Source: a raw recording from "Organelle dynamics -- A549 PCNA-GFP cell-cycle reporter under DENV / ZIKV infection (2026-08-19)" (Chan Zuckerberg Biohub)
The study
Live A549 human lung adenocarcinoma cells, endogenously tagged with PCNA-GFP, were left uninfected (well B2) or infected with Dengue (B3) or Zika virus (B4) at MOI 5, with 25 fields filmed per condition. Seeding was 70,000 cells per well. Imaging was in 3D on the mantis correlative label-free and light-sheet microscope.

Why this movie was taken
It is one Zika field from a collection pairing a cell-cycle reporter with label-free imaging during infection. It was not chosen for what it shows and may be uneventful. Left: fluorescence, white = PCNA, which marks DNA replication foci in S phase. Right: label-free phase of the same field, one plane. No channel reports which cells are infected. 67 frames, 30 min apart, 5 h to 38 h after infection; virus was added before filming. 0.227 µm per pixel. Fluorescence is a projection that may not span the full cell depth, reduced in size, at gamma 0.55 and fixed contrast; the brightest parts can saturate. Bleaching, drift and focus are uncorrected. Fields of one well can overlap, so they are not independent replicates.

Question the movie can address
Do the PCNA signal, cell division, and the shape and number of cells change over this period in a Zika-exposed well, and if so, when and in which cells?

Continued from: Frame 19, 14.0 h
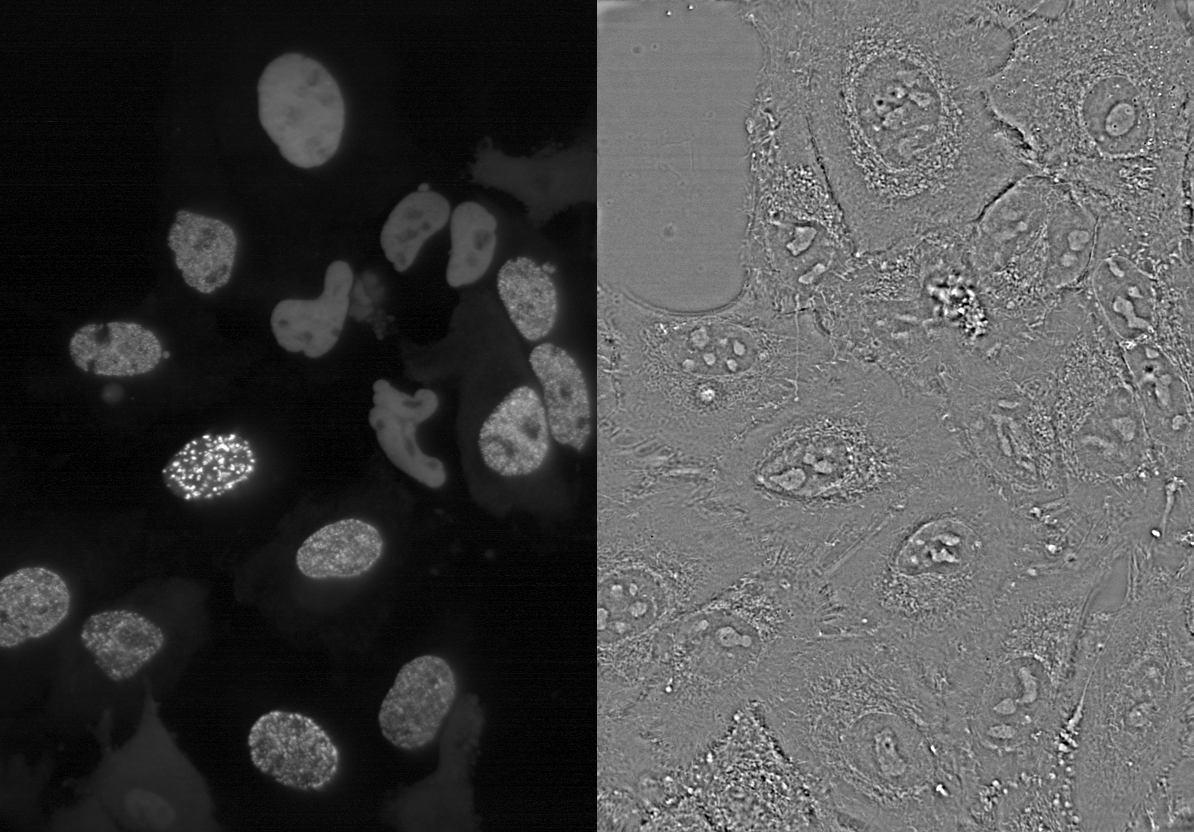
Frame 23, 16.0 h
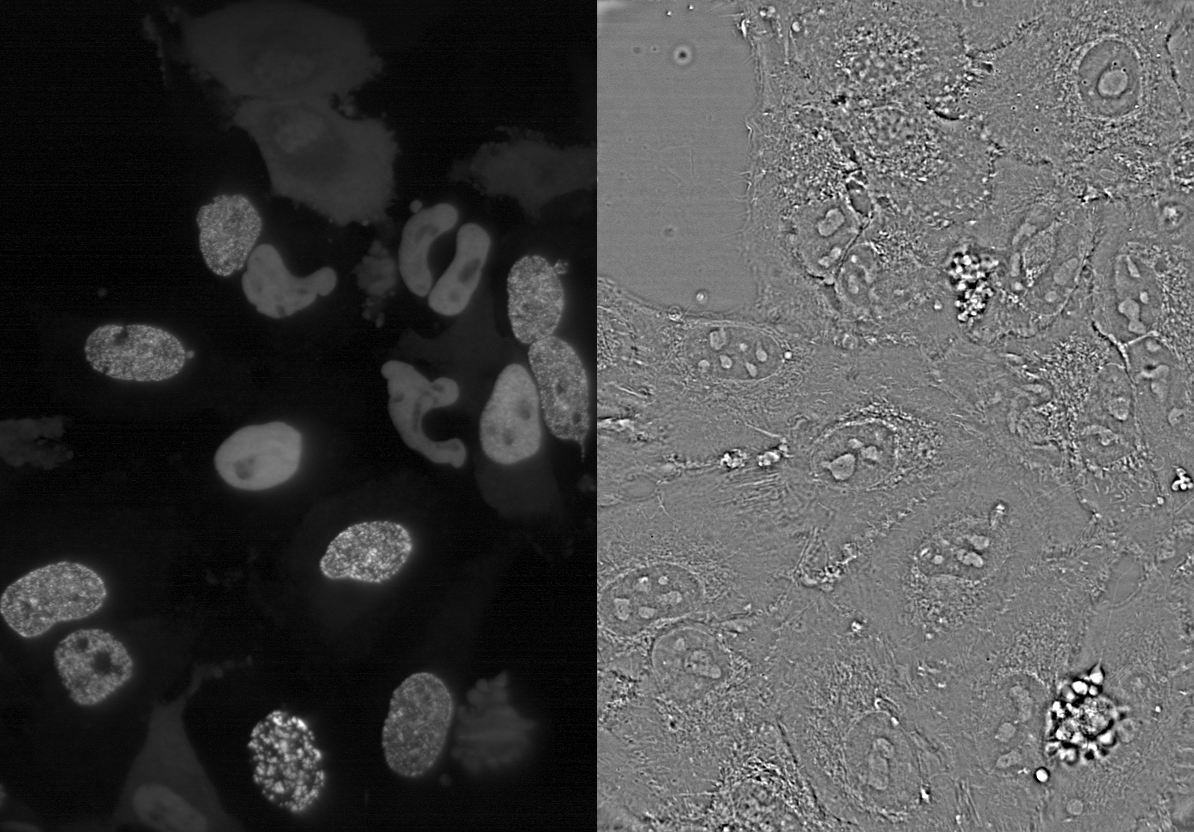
Division and S-phase exit continue, while an anucleate cell fragment contracts. The large diffuse nucleus at the top breaks down by 14.5 h, after about 2.5 h of G2: PCNA fills a rounded cell held by retraction fibres. Two adjoining daughters are visible at 15 h and have spread by 15.5 h; at 16 h at least the lower one shows a faint nucleus re-importing PCNA. That is again a prompt mitosis.

The large oval nucleus finishes replication. Its many bright foci merge into fewer, larger ones at 14.5 h, dwindle to a few spots by 15 h and are gone by 16 h, consistent with G2. One cluster nucleus also becomes diffuse by about 15.5 h, only about 4.5 h after its foci appeared and without a coarse late stage. It may have stopped replicating early, or its late foci may be too faint to see; its neighbours stay focal. The bottom nucleus coarsens toward later S.

At lower right, a dim, PCNA-filled body retracts from 15 h into a refractile, heavily blebbing mass. It appears to be the sheet that spread out of the granular cell's division, and no nucleus has been visible in it since 6 h. Contraction of an anucleate fragment is therefore likelier than apoptosis of a whole cell, and it says nothing about Zika.

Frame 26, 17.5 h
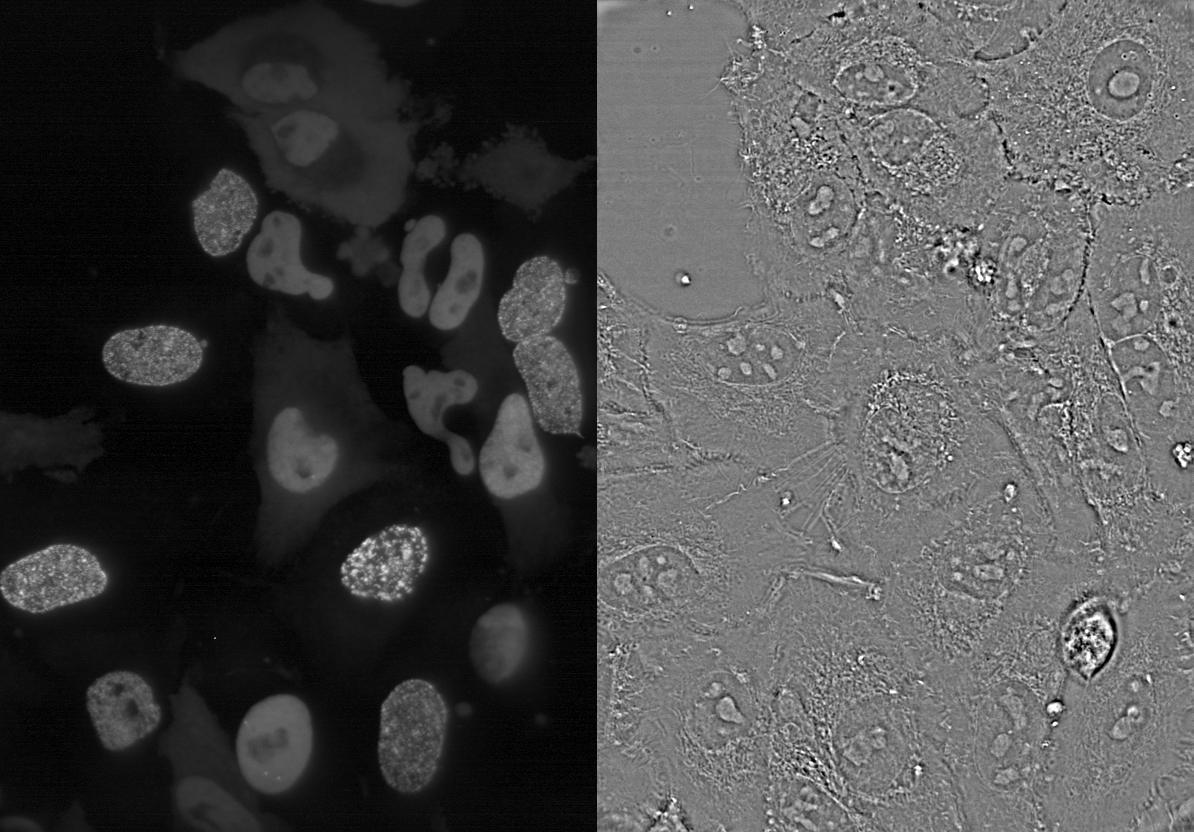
The nuclear envelope of the central nucleus, most likely the large oval one, has begun to leak. Diffuse in G2 at 16 h, it develops a deepening notch by 16.5–17 h. At 17.5 h PCNA appears throughout the still-spread cell while the nucleus dims but stays distinct. Early envelope breakdown at mitotic entry, after about 1.5–2 h of G2, is likeliest; in other cells, dynein pulling near the centrosomes indents the envelope beforehand. Interphase rupture remains possible until the cell rounds up.

The bottom nucleus finishes S phase quickly: dense foci at 16 h become sparse, large spots at 16.5 h, then disperse almost completely by 17 h. Its central neighbour's foci coarsen, as expected toward mid to later S. Both top daughters now concentrate PCNA in their nuclei, consistent with re-import in early G1.

The blebbing mass becomes a compact, refractile, tailed body by 16.5 h and stays that way. It neither divides nor respreads and never shows PCNA collapsing into nuclear fragments, as fits a contracted anucleate fragment.

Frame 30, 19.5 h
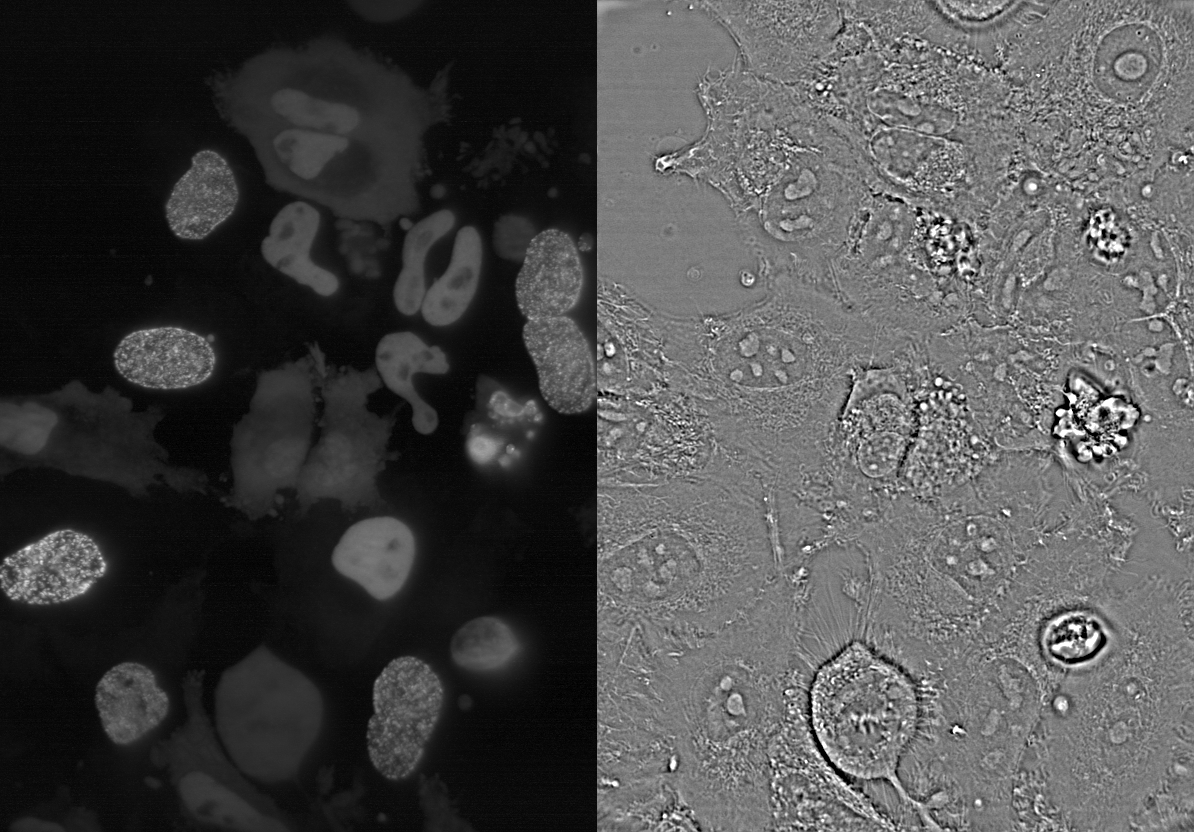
Division continues while one interphase cell clearly dies. The central cell rounds up by 18 h, with an unlabelled band across its PCNA that fits a metaphase plate; it divides by 19 h and both daughters flatten by 19.5 h, so the earlier leakage was mitotic envelope breakdown. Its neighbour finishes S phase abruptly: coarse foci at 18 h shrink to a few at 18.5 h and are gone by 19 h, some 12 h after it became focal. The bottom nucleus, in G2 since about 17 h, breaks down by 19.5 h; that cell is round, with chromosomes apparently aligned.

The pear-shaped diffuse nucleus beside the synchronized pair, the one that lost its foci early, is still intact at 18 h, though its cell is already blebbing. By 18.5 h PCNA breaks into bright bodies, and the cell shrinks into refractile fragments, strongly suggesting apoptosis outside mitosis. Nearby, the first divider's nucleus-free sheet also contracts and breaks up, about 10 h after it formed. Zika could contribute to the death, but nothing here marks infected cells.

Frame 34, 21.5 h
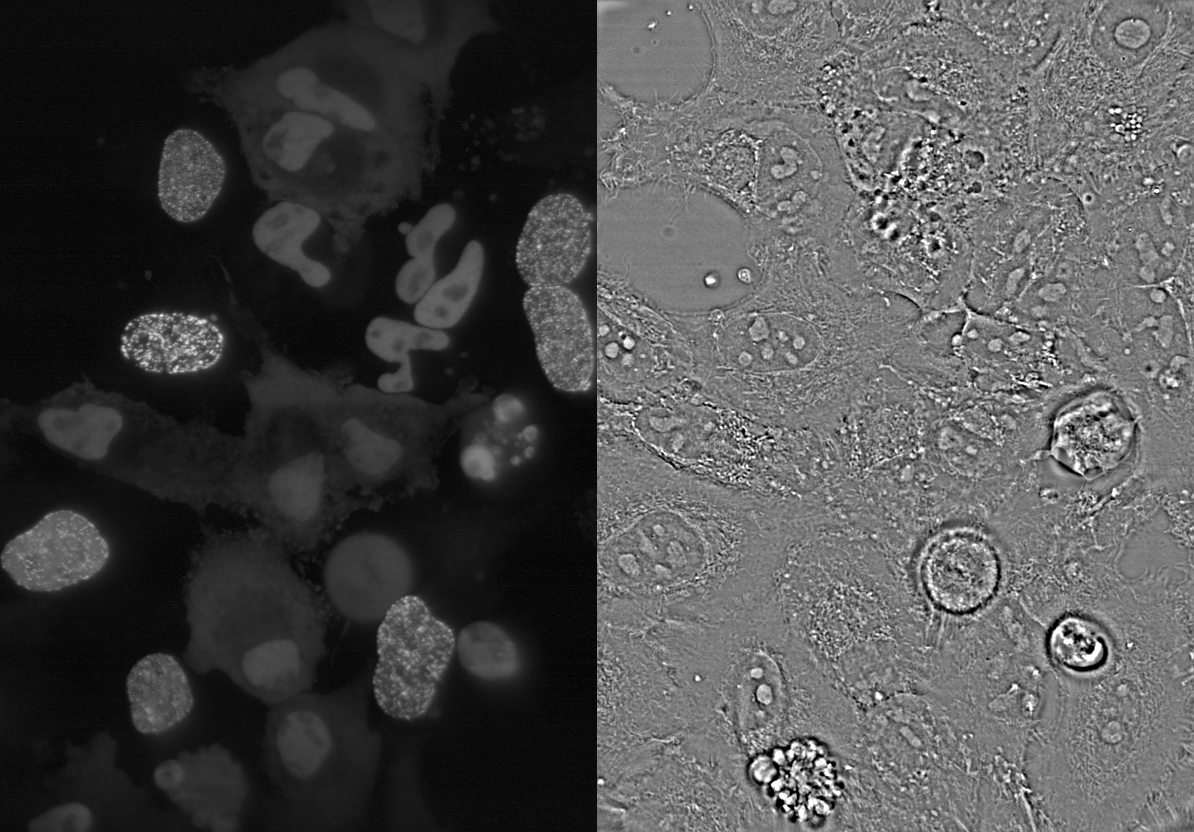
Two divisions proceed on time. The aligned bottom cell has split by 20 h, and both daughters re-import PCNA into nuclei by 21–21.5 h. The central neighbour, which lost its last foci by 19 h, breaks down its envelope by 20.5 h while still flat, then rounds up by 21 h, implying a G2 of about 1.5 h. It is still undivided at 21.5 h, too soon to call arrest.

Replication also advances. The upper-left oval nucleus develops coarser, brighter foci, while in the one below it foci fade as diffuse PCNA rises, either a change of replication pattern or clamp unloading.

At the bottom edge, a cell with a visible nucleus at 21 h becomes a blebbing, refractile mass by 21.5 h; early apoptosis is likely, though unconfirmed.

Each top daughter now holds a rounded, PCNA-poor zone beside its nucleus, granular in phase, and the nucleus is flattened or bent against it. In other cells, flaviviruses gather ER into perinuclear replication compartments, rising from about 16 h (PMC10754076). That is a plausible reading, but a swollen Golgi or lysosomal region would look similar here. The debris beside these daughters gives way to vesicles over their cytoplasm, perhaps engulfed remains.

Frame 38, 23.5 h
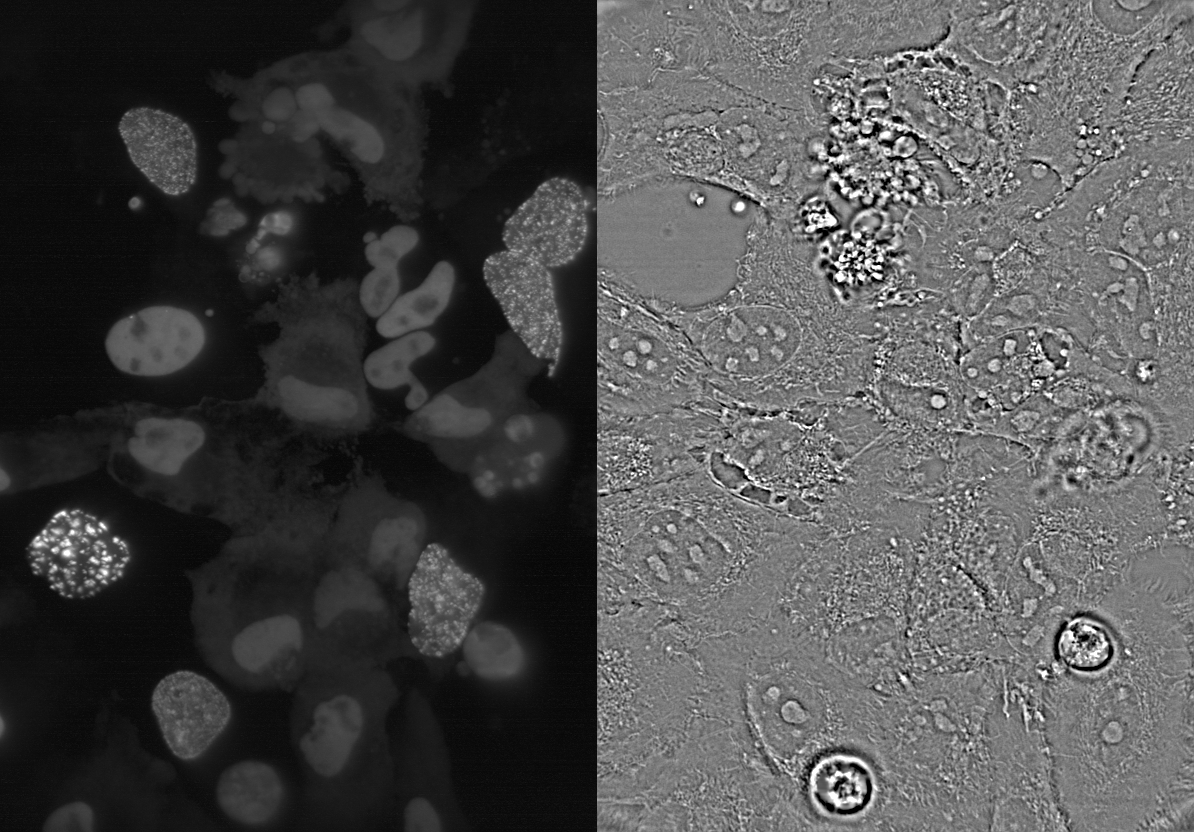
Cell death is becoming more frequent while neighbours still replicate and divide. Just below the top daughters, a cell with a lobed, diffuse nucleus, one of the former partner's daughters, is intact at 22 h. By 22.5 h its PCNA has collapsed into bright rounded bodies, and by 23 h it is in fragments, strongly suggesting apoptosis outside S phase and mitosis. By 23.5 h one top daughter, whose PCNA-poor zone beside the nucleus had kept enlarging, contracts and blebs as its nucleus gives way to rounded PCNA bodies, so it is probably dying too. The bottom-edge cell compacts into a refractile sphere that neither divides nor respreads, favouring death. Spread of Zika damage is possible, but untested without an infection marker.

The rounded central cell divides by 22 h, and both daughters have PCNA-rich nuclei by 23 h, excluding arrest. The upper-left nucleus with coarse foci loses them all between 22.5 and 23 h, entering G2 after about 12 h of S phase. The nucleus below it develops large, bright late-S foci, so its earlier fading was a change in replication pattern.

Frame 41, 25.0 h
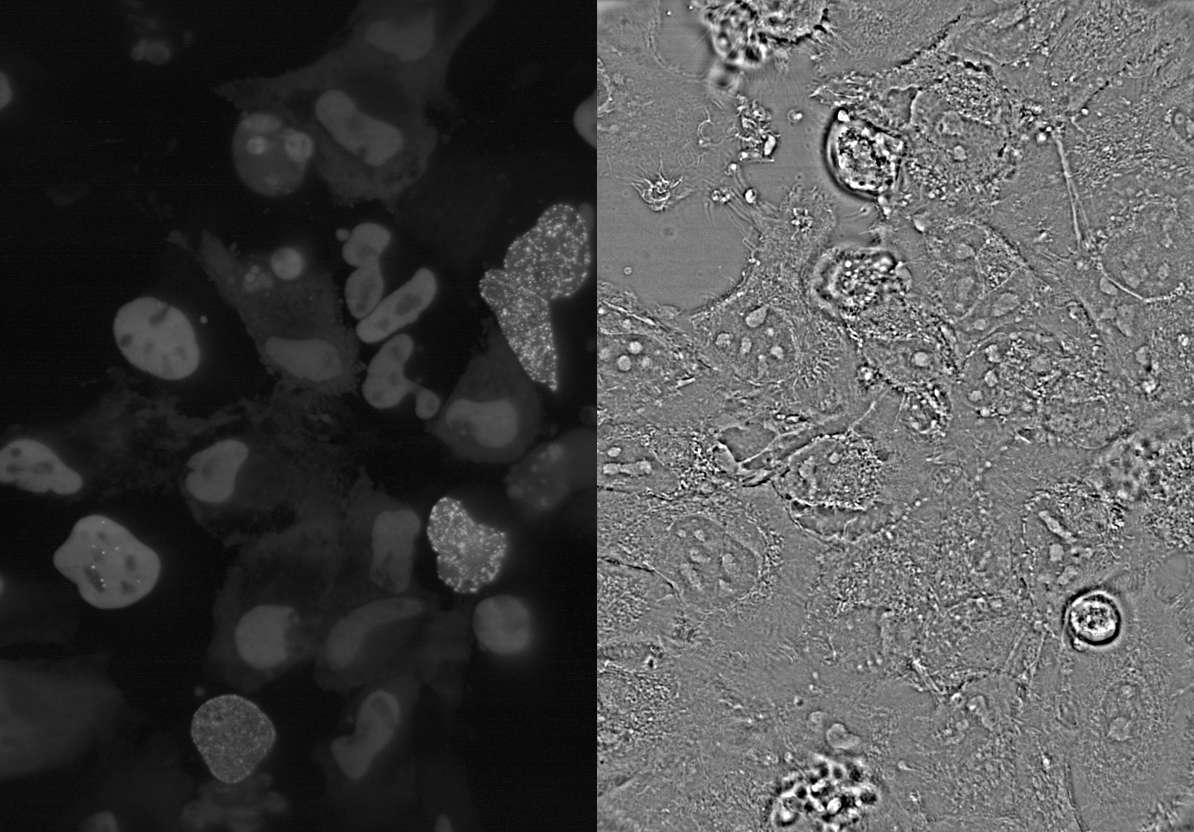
A cell that was replicating DNA now dies, so death in this field is not confined to non-S-phase cells. The upper-left nucleus beside the gap, the notched one that entered S phase at 7.5 h, still carries many fine foci at 23.5 h. By 24 h the foci are gone, the nucleus is pinched and the cell is blebbing. By 24.5 h it is a refractile mass with only faint PCNA bodies. Apoptosis is likely, with clamps probably lost as the chromatin collapsed.

The affected top daughter rounds up around PCNA bodies while its sister stays spread. The bottom-edge sphere bursts into a vesicle cluster by 24.5 h as its PCNA fades, supporting death.

Replication continues nearby. The nucleus with large late-S foci drops to a scattering by 24.5 h and about half a dozen at 25 h, and its lower-right neighbour's foci sharpen toward late S. The synchronized pair, in contact since 5.5 h, remains focal more than 15 h after entering S phase. That is slower than two cells here that finished in about 12 h, but uninfected cells filmed the same way take roughly 14–20 h, so it is not yet abnormal. Zika's role remains untested.

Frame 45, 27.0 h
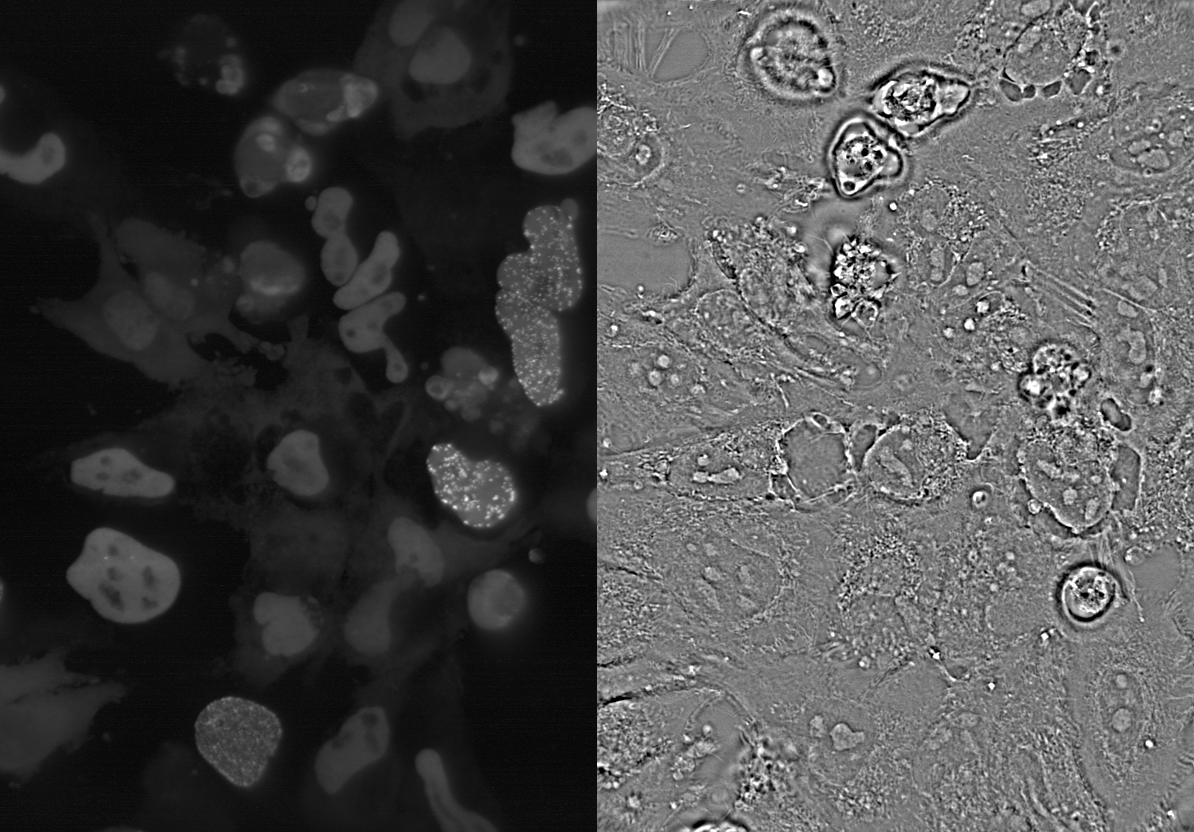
At least two more cells die, and probably a third, while others keep cycling. The cell beside the synchronized pair has an intact, diffuse nucleus at 25 h. It blebs by 25.5 h, and by 26.5 h its PCNA is split among rounded bodies, strongly suggesting apoptosis outside S phase. The surviving top daughter blebs by 26 h and contracts beside its dead sister by 27 h. A neighbour below, still spread with a visible nucleus at 26 h, is a refractile, blebbing mass by 27 h and may be dying too. Shared inheritance or local damage could explain this clustering; Zika remains untested.

Meanwhile, the upper-left nucleus that entered G2 by 23 h breaks down and its cell rounds by 26 h. It divides by 26.5 h, and faint daughter nuclei appear by 27 h. This G2 lasted roughly 3 h, within the 1.5–4 h range of earlier cells, and its mitosis was prompt.

The late-S nucleus below it has almost no foci left. In its lower-right neighbour the foci coarsen, while the synchronized pair's thin out, suggesting slow S-phase progress rather than complete arrest.

